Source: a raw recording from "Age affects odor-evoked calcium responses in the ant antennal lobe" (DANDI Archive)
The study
The authors image odour-evoked calcium signals in the antennal lobe of living clonal raider ants (Ooceraea biroi), asking whether odour coding differs between workers about two weeks old (nurse-like) and about two months old (forager-like). Ants received five general odorants, two alarm pheromones or the paraffin oil solvent.

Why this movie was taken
It is one of many recordings, here a solvent control in a 60-day-old worker. GCaMP6s is in Orco-positive olfactory sensory neurons, whose axons end in the glomeruli. Two-photon, right antennal lobe; up is lateral, right is anterior (the picture may be rotated or mirrored). Top row: mean of 4 planes 25-70 µm deep; bottom row: mean of 4 planes 85-130 µm deep. Left: fluorescence. Right: change from the mean of the first 3 volumes (dark grey none, brighter a rise, black a fall). 40 volumes, 1.21 s apart, 0 to 47.18 s; 0.385 µm per pixel. Paraffin oil triggered from 2.4 to 7.4 s (the raw file says triggered at 3 s). Planes were aligned in x and y only, so depth shifts can cause flicker or bright and dark mottling; bleaching is uncorrected. Glomeruli outside these planes are missed. Contrast differs between rows.

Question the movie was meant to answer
Does fluorescence in the antennal lobe change during or after the solvent stimulus, where and when, and can any change be told apart from movement or bleaching?

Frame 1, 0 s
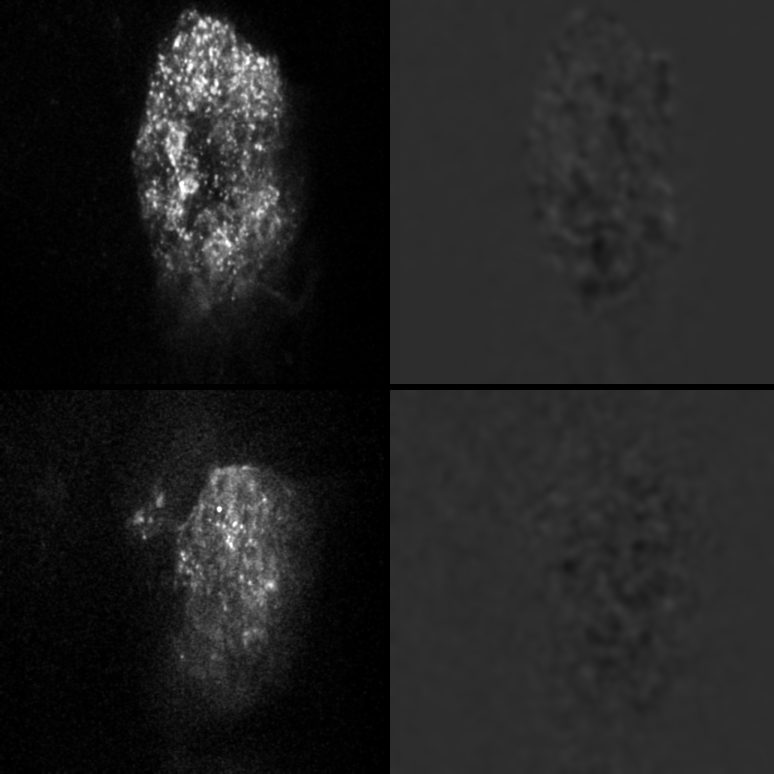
Orco-positive olfactory sensory neurons send their axons from the antenna into the right antenna's lobe, where neurons sharing a receptor typically converge on a glomerulus and synapse onto projection neurons and local interneurons. In ants the lobe holds several hundred glomeruli. When an odorant opens the receptor–Orco channels, spikes reach these terminals, voltage-gated calcium channels open, and calcium entering the terminals brightens GCaMP6s over about a second, then fades more slowly. An odour should therefore light up discrete glomeruli. Paraffin oil alone tests what the solvent, and perhaps the air puff that carries it, evoke in this old, forager-aged worker.

The terminals are at rest now, 2.4 s before the trigger. Basal GCaMP6s fills the shallow lobe with densely packed bright puncta, probably axon terminals and varicosities, around a dimmer core that may hold fewer labelled axons. Deeper neuropil is dimmer and more streaked, with a small separate labelled cluster on its posterior side. The change maps show only faint, fine mottling with slight dark patches, and no glomerulus-sized rise. Because this volume contributes to its own baseline, that mottling sets a provisional noise floor, from photon noise and small movements, which any solvent response must exceed.

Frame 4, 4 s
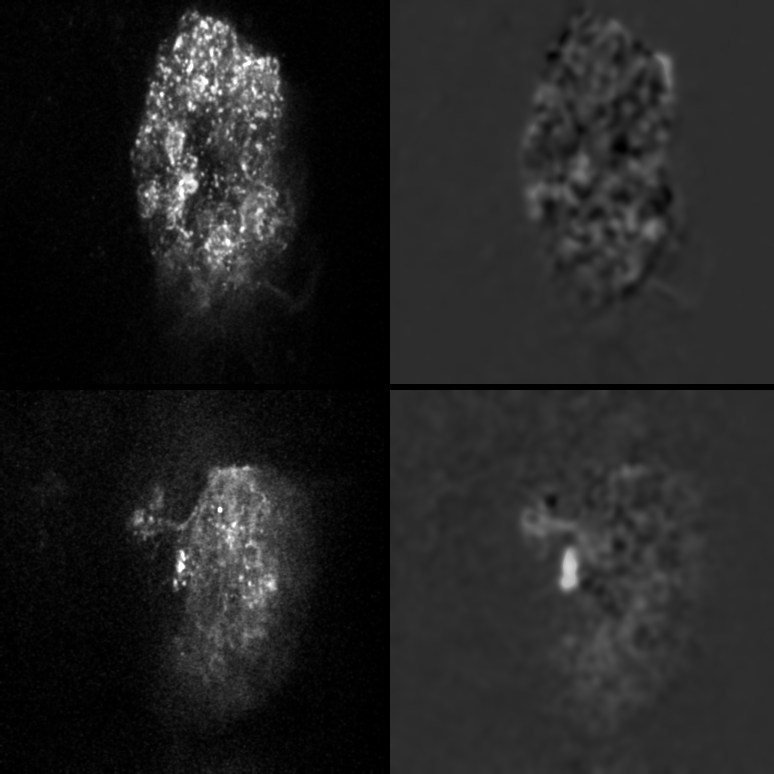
The solvent pulse, about 1.2 s old, coincides with one strong focal GCaMP6s rise. Puncta at the posterior edge of the deep lobe, several already visible at rest, brighten in place into a compact, elongated cluster; the two at its medial end, dim before, gain about two- to fourfold. Calcium entry into olfactory axon terminals could do this within one volume, but so could a small depth shift that brings them into better focus.

Both lobes also brighten diffusely, by about 5% in the shallow lobe and 7% in the deep one. Weak, widespread calcium entry could cause this, yet the tissue has moved too. The shallow lobe has broken into stronger bright and dark mottling with a bright strip along its anterior rim, and a thin strand joining the small posterior cluster to the main lobe shows more clearly, beside a patch that darkened. Such mixed gains and losses fit displacement better than synaptic drive. The posterior-edge rise has no matching loss beside it, so sideways sliding explains it poorly; a depth shift remains possible. A calcium response should fade on its own; displacement should persist or reverse together with the mottling. The earlier noise floor was too low for a moving lobe.

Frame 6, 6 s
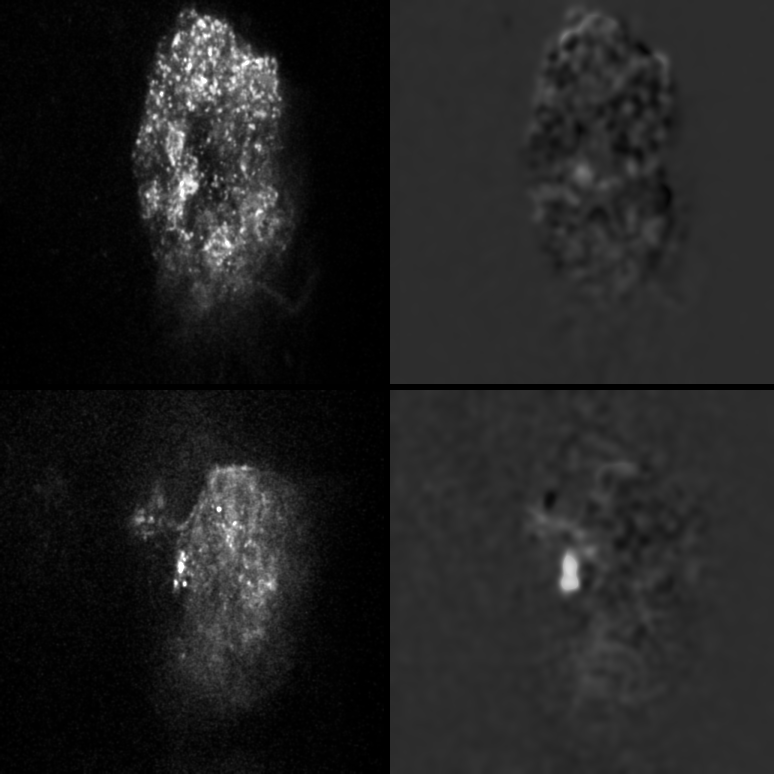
The terminals at the posterior edge of the deep lobe stay strongly bright while the solvent is on, with the same puncta in the same arrangement in each volume. The two medial puncta keep climbing between 4 and 6 s, as calcium would if a few olfactory axons went on firing. The brightest puncta saturate the fluorescence image, so a small further rise or decline in them could be hidden.

The surrounding tissue behaves differently. The diffuse brightening seen at 4 s has gone from both lobes by 6 s, too brief for a response that follows the whole pulse. The shallow lobe's mottling has softened and rearranged, its anterior rim strip has faded, and the strand to the small posterior cluster weakens and then changes shape. The cluster's persistence while these patterns shift favours a calcium response over whole-lobe movement, but a local depth shift is not excluded. The trigger could be paraffin oil, airflow or chance spontaneous firing.

A weaker rise beside the shallow lobe's dim core also outlasts the mottling around it. It may be a second small response, but it barely exceeds the movement noise.

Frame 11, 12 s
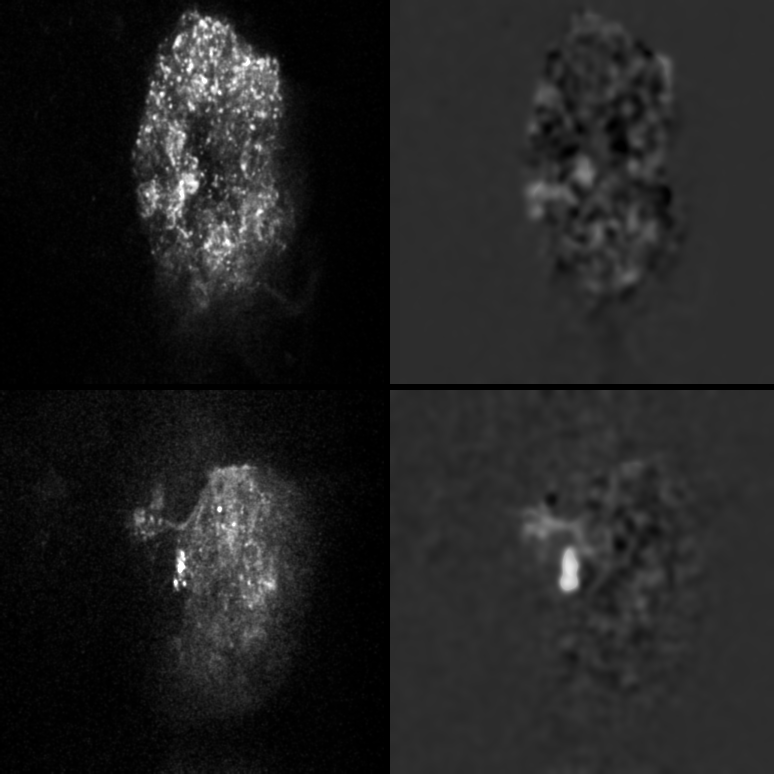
The posterior-edge terminals of the deep lobe still hold high GCaMP6s signal almost 5 s after the solvent ended. Calcium that entered only during the pulse should largely have been cleared, so persistence would need continued firing or a lasting depth shift.

The lobe seems to move out and back. Around 7-8 s the shallow mottling, the strand to the small posterior cluster and its paired dark patch nearly vanish; by 10-12 s they return in much the same places, the strand stronger than before. The posterior-edge terminals follow the same schedule: their medial puncta lose about 40% at 7 s and recover by 10 s, which weakens the case that they act independently of their surroundings. Yet even at 7 s those puncta stay more than twice as bright as at rest while their surroundings are near baseline, so calcium entry may still underlie part of the rise, with movement modulating its size.

The rise beside the shallow core also fades and returns with the mottling, joined by one at the lobe's posterior edge, so I now read it as probably movement rather than a second response.

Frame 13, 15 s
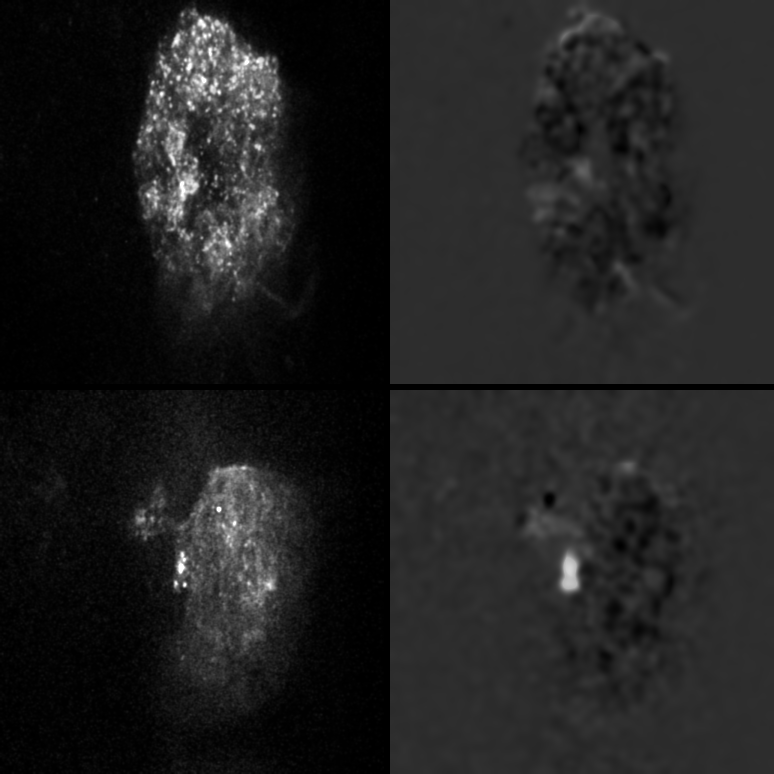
The posterior-edge terminals of the deep lobe remain bright about 7 s after the solvent ended, but their signal is beginning to shrink: the rise narrows, mainly at its lateral end, and is slightly weaker by 15 s. Calcium clearance as firing wanes could explain this, but the lobe is moving again.

The shallow lobe gains a thin bright line along its lateral rim, and a fine process, probably a labelled axon, brightens beyond its anteromedial edge. Within both lobes the mottling turns mostly dark. The strand to the small posterior cluster weakens while its neighbouring dark spot deepens. Outlined edges fit displacement, and patchy losses within about 2 s are too quick and uneven for bleaching alone. Broad inhibition of axon terminals would not outline the rim.

My "out and back" description was too simple, since the lobe now shows a new pattern. The terminals' persistence through several patterns keeps calcium plausible, though a lasting local depth shift remains possible.

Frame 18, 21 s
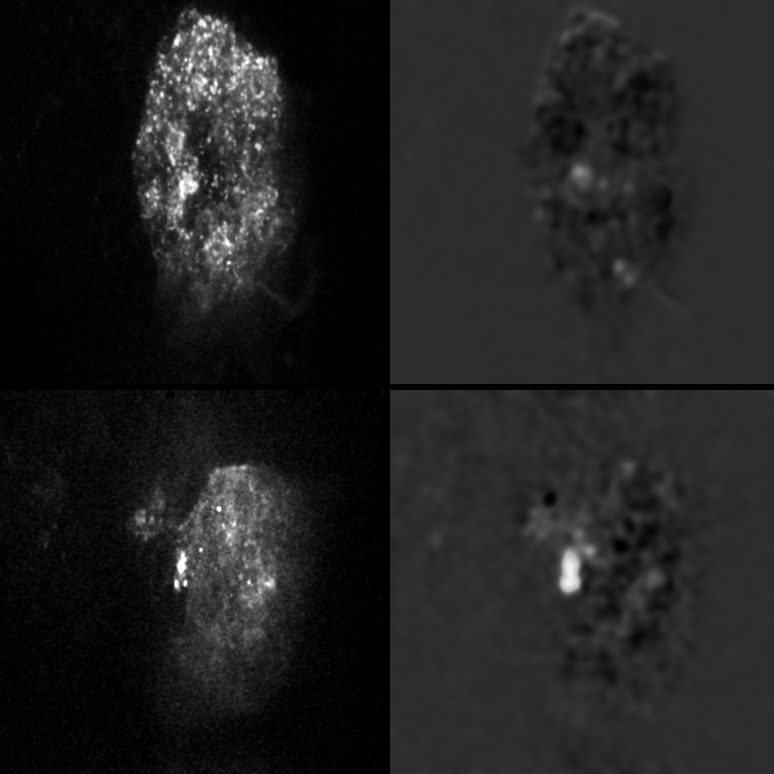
The posterior-edge terminals of the deep lobe have not returned to rest 13 s after the solvent ended. Their signal stays high and, by 21 s, is brighter and longer than at 15 s. This weakens my suggestion that the narrowing at 15 s was the start of calcium clearance. Renewed firing could refill the terminals, but a lasting depth shift, modulated by smaller movements, now explains the persistence and regrowth more simply.

The surrounding tissue is still moving. Signal loss in both lobes deepens around 17-18 s and then partly lifts, a recovery that bleaching alone would not give. The fine process beyond the shallow lobe's anteromedial edge fades, returns at 19 s and weakens again.

Small rises sharpen just anterolateral to the bright terminals, beside the shallow core and near the base of that process. They could be weak, late axonal activity, but they emerge as the mottling rearranges and none is locked to the solvent, so displacement is the likelier cause.

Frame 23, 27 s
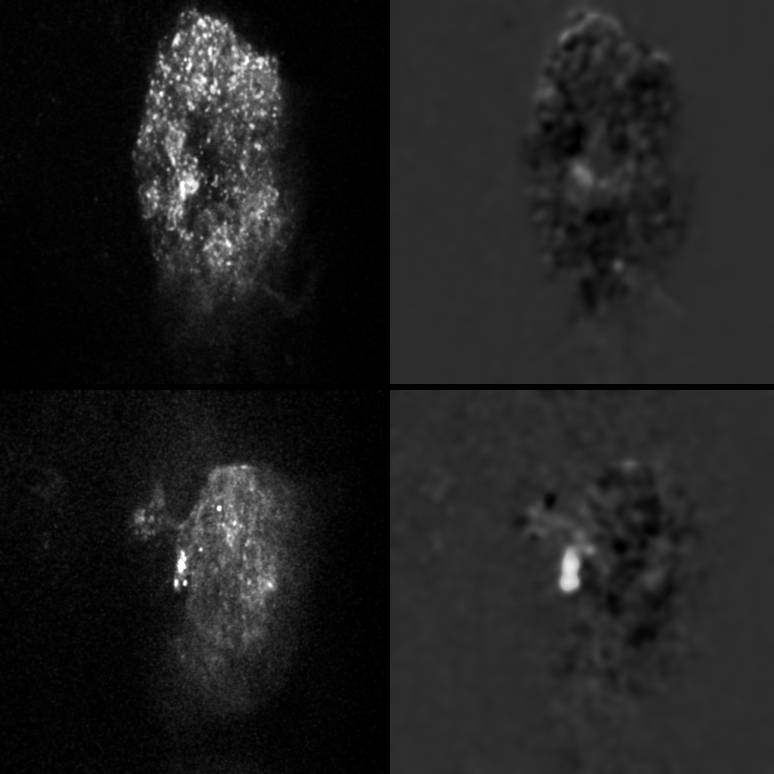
The posterior-edge terminals of the deep lobe hold a plateau: almost 20 s after the solvent ended, the same bright puncta remain in the same arrangement, with no net decay since 21 s. One solvent-driven calcium transient should have cleared by now. Continued firing, or calcium overload in stressed axons, could keep GCaMP6s bright, but a lasting local depth shift needs no ongoing activity.

The lobe also keeps moving. At 24 s the mottling sharpens in both depth ranges, the strand to the small posterior cluster strengthens and the bright terminals appear slightly longer; one volume later the mottling softens. That shared timing suggests movement modulates all of these signals.

The late rise near the base of the fine process has largely faded, while the one beside the shallow core persists weakly and fluctuates. Signal loss across both lobes is becoming more even between movements, so bleaching may now contribute. I see no new glomerulus-sized response.

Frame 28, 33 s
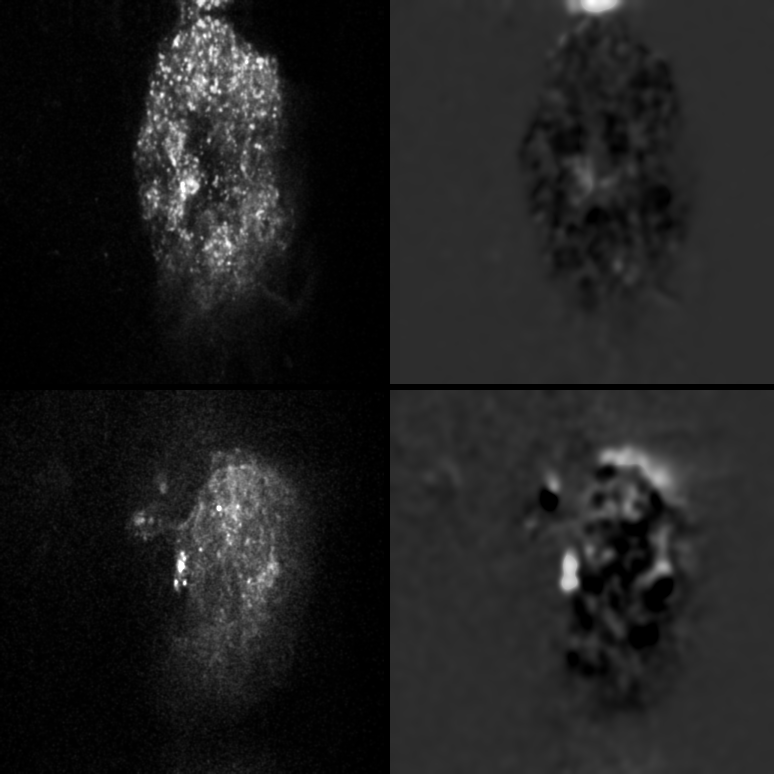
The whole antennal lobe has probably slid laterally by several micrometres over the last few seconds. About half of the deep-lobe signal now lies roughly 6 µm more laterally, leaving a bright anterolateral rim, large dark gaps and a paired gain and loss at a spot beside the small posterior cluster. The shallow lobe keeps its outline, but the bright patch beyond its lateral tip, faint at 30 s and strong by 33 s, is a mirror image of the tip itself, the edge filling left when alignment pulls displaced planes back. It is therefore neither calcium nor newly exposed axons, and it shows that the shallow tissue moved too. The deep jump within one volume probably marks planes that alignment stopped correcting, so the tissue itself may have moved more gradually. Contraction of a muscle or settling of the brain could drive this; nothing here separates them.

The posterior-edge terminals and the small posterior cluster stay put, probably because their planes are still corrected. The terminals keep the same punctate pattern, slightly narrower. They dimmed by roughly a tenth while the strand beside them faded between 29 and 31 s, which again fits movement in depth modulating a rise that remains well above rest.

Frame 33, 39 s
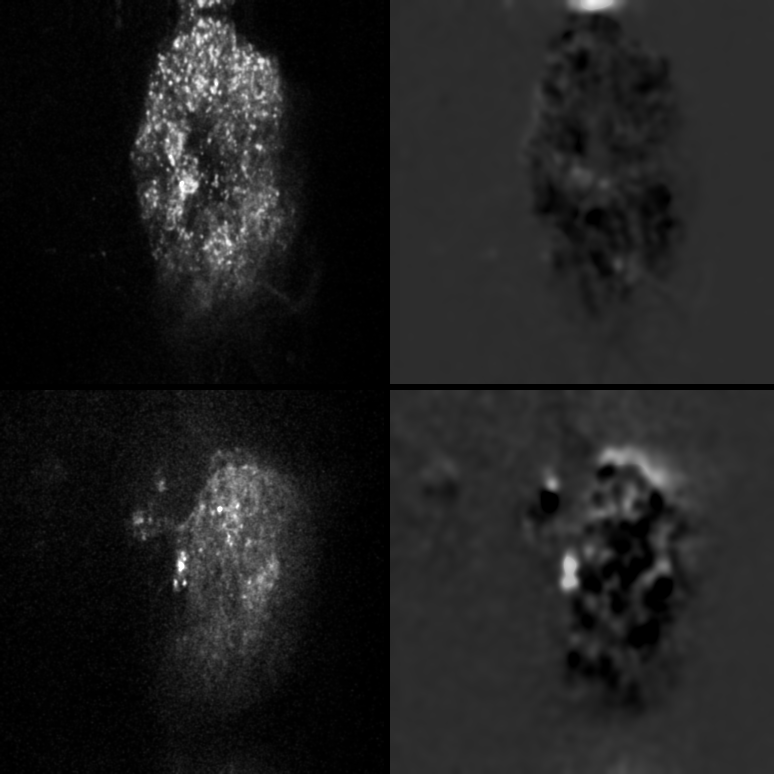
The deep lobe stays split between two positions instead of springing back. About half its signal keeps the same offset of roughly 6 µm for at least 6 s, with the anterolateral rim and the paired gain and loss beside the small posterior cluster in nearly the same arrangement. The mirror image beyond the shallow lobe's tip persists too, so the tissue itself has probably settled in its lateral position. A brief contraction or pulsation should have reversed.

Against this steadier background, the posterior-edge terminals weaken: their rise narrows and is less intense by 39 s, and the two medial puncta lose roughly a fifth since 33 s, though the arrangement holds. The strand changes little meanwhile. Slow calcium clearance as firing wanes could do this, as could bleaching or drift out of these planes. The fall is modest, and a similar narrowing at 15 s reversed, so it is not yet a clear decay.

The shallow lobe's losses flicker, and the weak rise beside its core fades. No new glomerulus-sized response appears.

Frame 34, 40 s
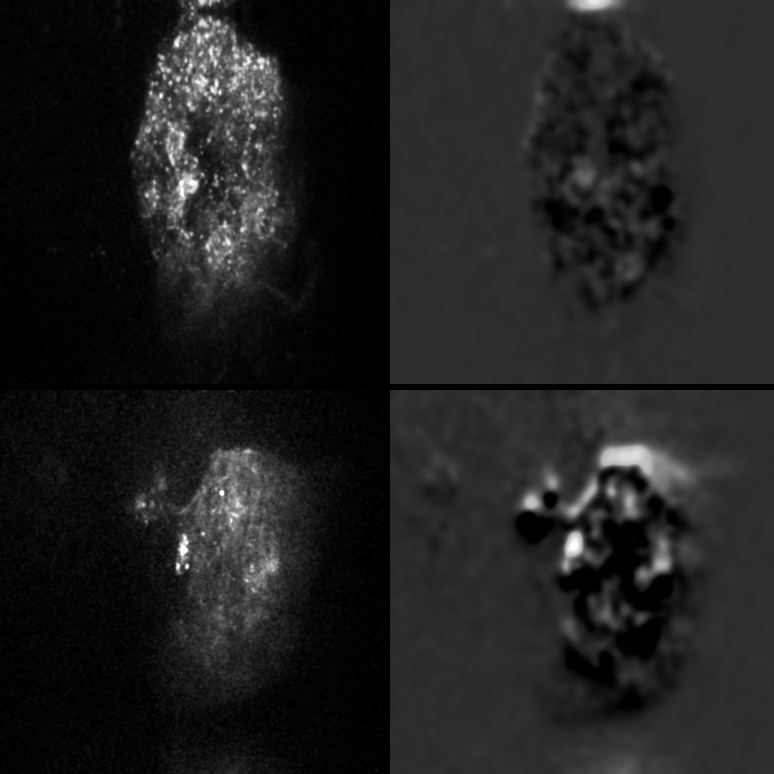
The rest of the deep lobe jumps laterally within one volume, and this time its posterior-edge terminals and the small posterior cluster go with it. All the deep signal now shares the roughly 6 µm offset that half of it took at 33 s. The lobe's lateral margin thickens into a bright cap, the small cluster leaves a dark patch on its medial side, and the strand between cluster and lobe reappears as a bright line. Because the step matches the earlier one, the tissue probably lay there already and alignment has now failed in the remaining deep planes. Olfactory axons firing together would not move their puncta as a group. The shallow lobe's steadiness does not show that its tissue stayed still, since the mirror image beyond its tip means its planes are still being pulled back.

Followed to their new position, the terminals keep their arrangement and are about 15% brighter than at 39 s, so that dimming did not continue as a calcium decay. The change map exaggerates their intensity because it now compares them with dimmer tissue. They remain bright more than 30 s after the solvent ended.

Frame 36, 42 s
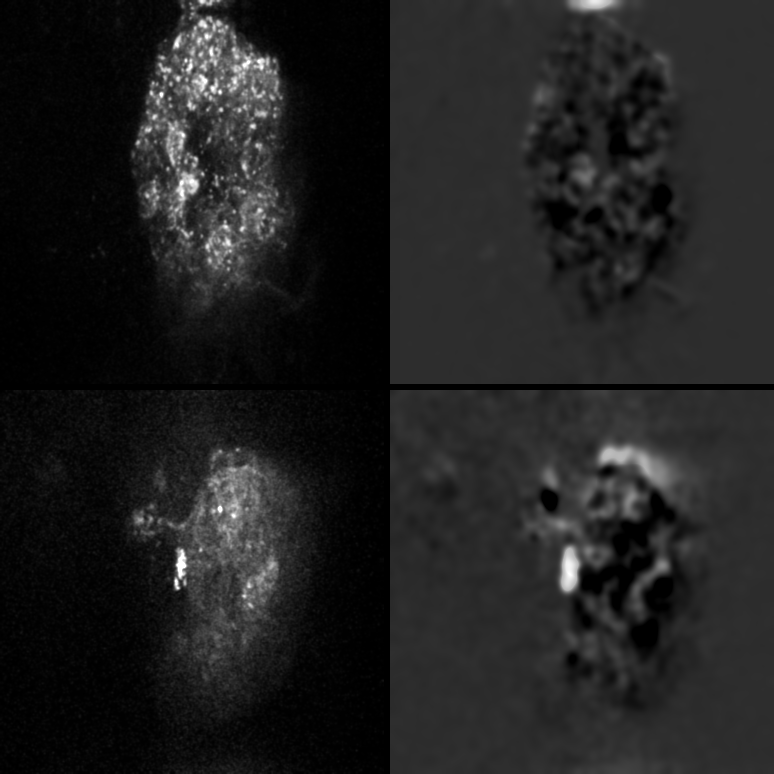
Half of the deep lobe returns to its earlier position in one volume, after the whole lobe had held its displaced shape through 41 s. The posterior-edge terminals and the small posterior cluster move medially by the same 6 µm or so, while the other half keeps its offset, so a thinner anterolateral rim remains and the lateral margin looks doubled. Bleaching could not reverse like this, so many of the lost dark gaps were displacement. A return by exactly the earlier step fits recovered alignment in some planes better than tissue springing back; the mirror image beyond the shallow lobe's tip shows that the lobe is still displaced.

The terminals again show a long, strong rise, and the strand brightens with them. Offset planes do not explain their dimming at 39 s, because the terminals were in place then as now. Within the cluster the lateral puncta brighten while one at the medial end dims. A shared fall or rise in calcium would not readily do this, so a change in depth probably contributes. Bleaching alone cannot have caused a dimming that recovers. Their brightness near the original position still argues against sideways sliding, leaving sustained calcium or a lasting depth shift.

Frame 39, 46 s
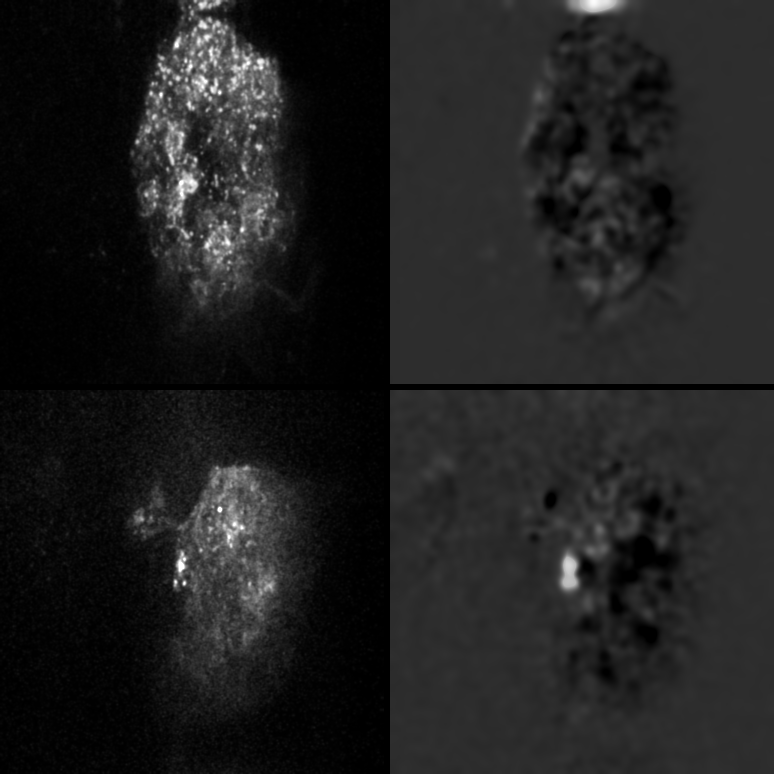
The deep lobe regains nearly its starting outline in one volume, after holding its doubled shape from 42 to 45 s. The anterolateral rim vanishes and the signal around the small posterior cluster moves toward baseline, so those changes were displacement. All the deep planes now appear realigned, but the mirror image beyond the shallow lobe's tip persists, so the tissue has probably not gone back. Patchy losses remain in the neuropil, where bleaching and residual depth mismatch probably both contribute.

The posterior-edge terminals give a smaller, weaker rise, pinched into two parts. Their lateral puncta and the strand dim while the medial punctum that had faded at 42 s brightens again, so a change in depth explains this better than calcium clearance. Yet the two medial puncta stay roughly three times as bright as at rest, with the lobe best aligned and almost 39 s after the solvent ended. Sideways sliding cannot explain that remainder; prolonged calcium elevation or a lasting local depth shift could.

The shallow lobe's mottling softens too. This cluster therefore remains the only focal change that began with the solvent and lasted, and it is ambiguous, not a clear solvent response.

